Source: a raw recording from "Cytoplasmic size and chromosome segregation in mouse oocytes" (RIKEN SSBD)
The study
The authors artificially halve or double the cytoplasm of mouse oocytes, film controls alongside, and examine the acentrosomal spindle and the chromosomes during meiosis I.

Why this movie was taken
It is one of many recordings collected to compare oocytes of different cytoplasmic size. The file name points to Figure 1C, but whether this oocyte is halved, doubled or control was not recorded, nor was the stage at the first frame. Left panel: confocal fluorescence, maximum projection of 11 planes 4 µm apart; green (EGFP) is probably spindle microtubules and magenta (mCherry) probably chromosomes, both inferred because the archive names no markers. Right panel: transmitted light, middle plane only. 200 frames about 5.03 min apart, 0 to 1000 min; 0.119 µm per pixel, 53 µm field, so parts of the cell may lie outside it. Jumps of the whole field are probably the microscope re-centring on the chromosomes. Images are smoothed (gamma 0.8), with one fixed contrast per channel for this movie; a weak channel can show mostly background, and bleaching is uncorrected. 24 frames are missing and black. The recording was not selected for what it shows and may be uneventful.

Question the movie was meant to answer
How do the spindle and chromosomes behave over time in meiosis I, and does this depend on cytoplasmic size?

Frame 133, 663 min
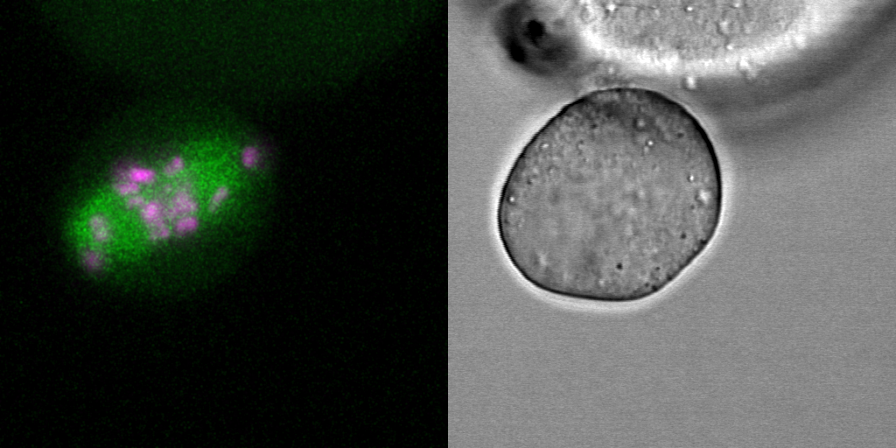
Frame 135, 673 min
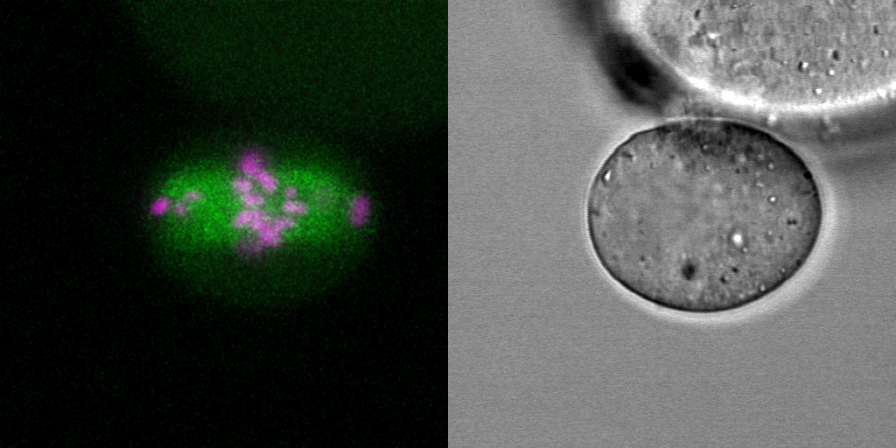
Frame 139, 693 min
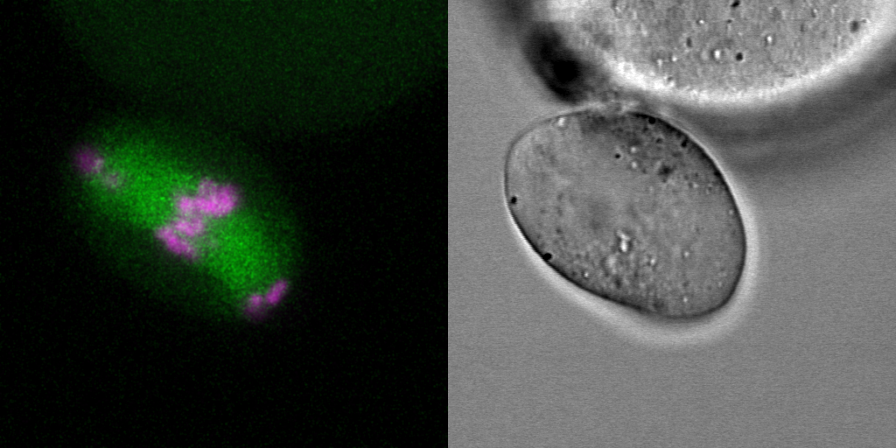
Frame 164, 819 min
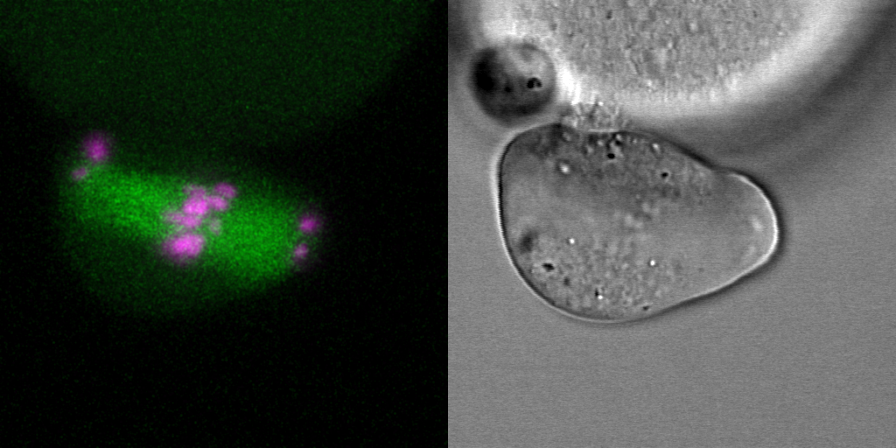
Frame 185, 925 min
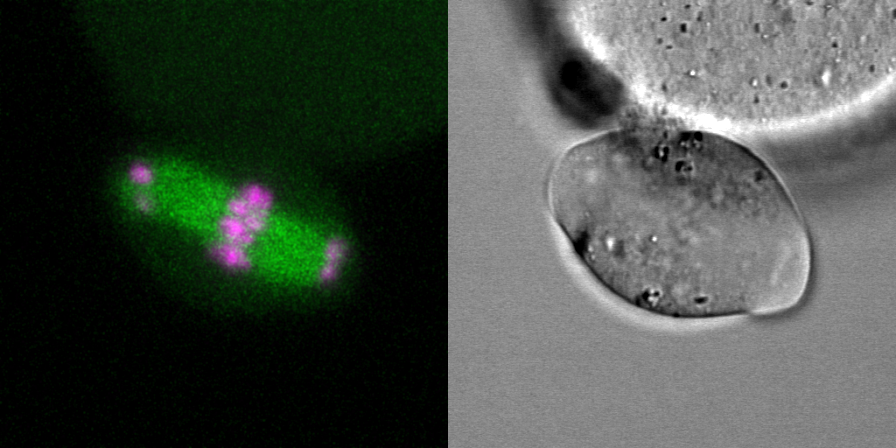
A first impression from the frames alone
Small chromosomes stay at both poles for over five hours, in similar number at each end. Seen: from 663 min, chromatin bodies sit at both poles while the rest form an equatorial plate. From about 819 min each pole usually shows two bodies, and they look smaller than the plate clumps. None is seen joining the plate by 1000 min. Known: dyads attached to one pole normally reorient through error correction, whereas single chromatids cannot biorient and tend to stay near a pole. Inference: the two-sided balance raises the possibility that one or two dyads lost sister cohesion early and sent chromatids to opposite poles. Syntelic or unattached dyads trapped between spindle and cortex are equally possible. Individual bodies cannot be tracked through all frames.

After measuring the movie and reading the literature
Polar body chromosomes stuck at both spindle poles
In one small cell discarded by a dividing mouse egg, most chromosomes lined up mid-spindle, but about a tenth of the chromosome material sat at each end for five hours, possibly because those chromosomes never switched from being held by one pole to being held by both.

One polar body of four viewed shows this, and the cause could not be tested: no kinetochore or cohesin marker and no z-stack is available.

After anaphase I this oocyte gave off a large polar body, which built a bipolar spindle. By 694 min most of its chromosomes formed a plate, while two groups sat at the spindle ends. In all 55 usable frames from 139 to 200 both groups are present, with 10.4% of the chromatin signal on the left and 10.6% on the right and no significant drift over 307 min. No body was detected between plate and pole, where the same test easily finds an injected body with 3% of the signal. An exchange within the 15 min gap at frames 149-150 is not excluded. Usually two bodies are resolved per end.

The bodies are smaller than plate clumps, but those are merged chromosomes. Against bodies before alignment they are only slightly smaller (118 versus 132), and each pole holds 1.8 to 2.1 mean dyads. Projection lowers the aligned total by 14% and so inflates pole shares somewhat; it cannot create two lasting groups.

The simplest reading is ordinary meiosis II behaviour left unfinished. In mouse oocytes, dyads first travel poleward, some by about 15 µm, with syntelic attachments, then biorient within 70 ± 20 min. This movie's oocyte also shows chromatin at its spindle ends. In the polar body some chromosomes reached a similar distance (12.6-13.6 µm) and stayed. All four bodies fit the dyad size range, two exceed the largest chromatid, and sizes do not match across poles as sisters should.

The balance speaks against this. Four mono-oriented dyads would split two and two with totals as close as this in only about 6-11% of cases, and one body carries just half a mean dyad. Separated chromatids would explain the balance but need about four per end, seen in one frame on one side. Trapping against the cortex also remains open. I put intact mono-oriented dyads at about 65%.

None of three other movies repeats the pattern. One polar body keeps chromosomes at both ends of a bent spindle without a clear plate, one leaves focus and field, one is distorted. No rate or group claim follows.

The record's abstract concerns meiosis I and does not mention the polar body; the full paper was not found. Polar chromosomes are well known; I found none described in a first polar body. This is one clear case of a known kind, in a cell normally discarded.

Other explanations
1. Prematurely separated chromatids at opposite poles, about 17%. For: equal totals at both ends, no return, two bodies (0.48, 0.71) within chromatid range. Against: 1.8-2.1 mean dyads per pole would need about four split dyads and four chromatids per end, while 4 were segmented in 1 of 55 frames on the left and 0 of 55 on the right; the largest bodies are too bright for one chromatid unless two overlap; sizes do not match across poles.
2. Unattached chromosomes trapped between spindle end and cortex, about 15%. For: bodies lie at the edge of the spindle signal and follow the poles; the cell bulges at its ends in the supplied stills. Against: nothing separates trapping from attachment; no test possible here.
3. Artefact, under 1%: debris, defocus or projection. Against: both groups persist in 55 of 55 frames through re-centring and rotation.

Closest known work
Nearest: PMC6680117 (opened), live mouse oocytes from anaphase I to metaphase II. Same: poleward excursion to about 15 µm and syntelic attachment near poles. Differs: in the oocyte chromosomes return (70 ± 20 min); the first polar body is only called deteriorating in the passages read. Left as new: one polar body where most chromosomes align but about a tenth stays at each pole for 307 min.
PMC9101661 (opened in passages): review of polar chromosomes in mitosis, delays of a few hours; centrosomal cells.
PMC5454377 (opened in passages): misaligned chromosomes in 15% of young and 45% of old meiosis II eggs, premature sister separation in 8% and 63%; keeps both main readings plausible.
PMC12618256 (opened in passages): REC8 degradation in eggs gives up to four scattered single chromatids; induced, not in polar bodies.
PMC7125192 (opened in passages): softened cortex and misalignment in meiosis I.
No report for a first polar body came up in searches, which see titles and abstracts only.

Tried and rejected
A first gap metric overlapped the pole bodies and gave false signal; replaced by a narrower zone with an injected control. My earlier statement that pole bodies are not small was based on shares of a reduced total; in absolute flux they are slightly smaller than earlier bodies, and it is narrowed. Cell size from green background merged polar body and oocyte. Counting chromatids from lobes was rejected, since a projection of 4 µm planes cannot separate lobes from overlap. The Mann-Whitney p-values are descriptive only, since the same bodies are measured repeatedly.

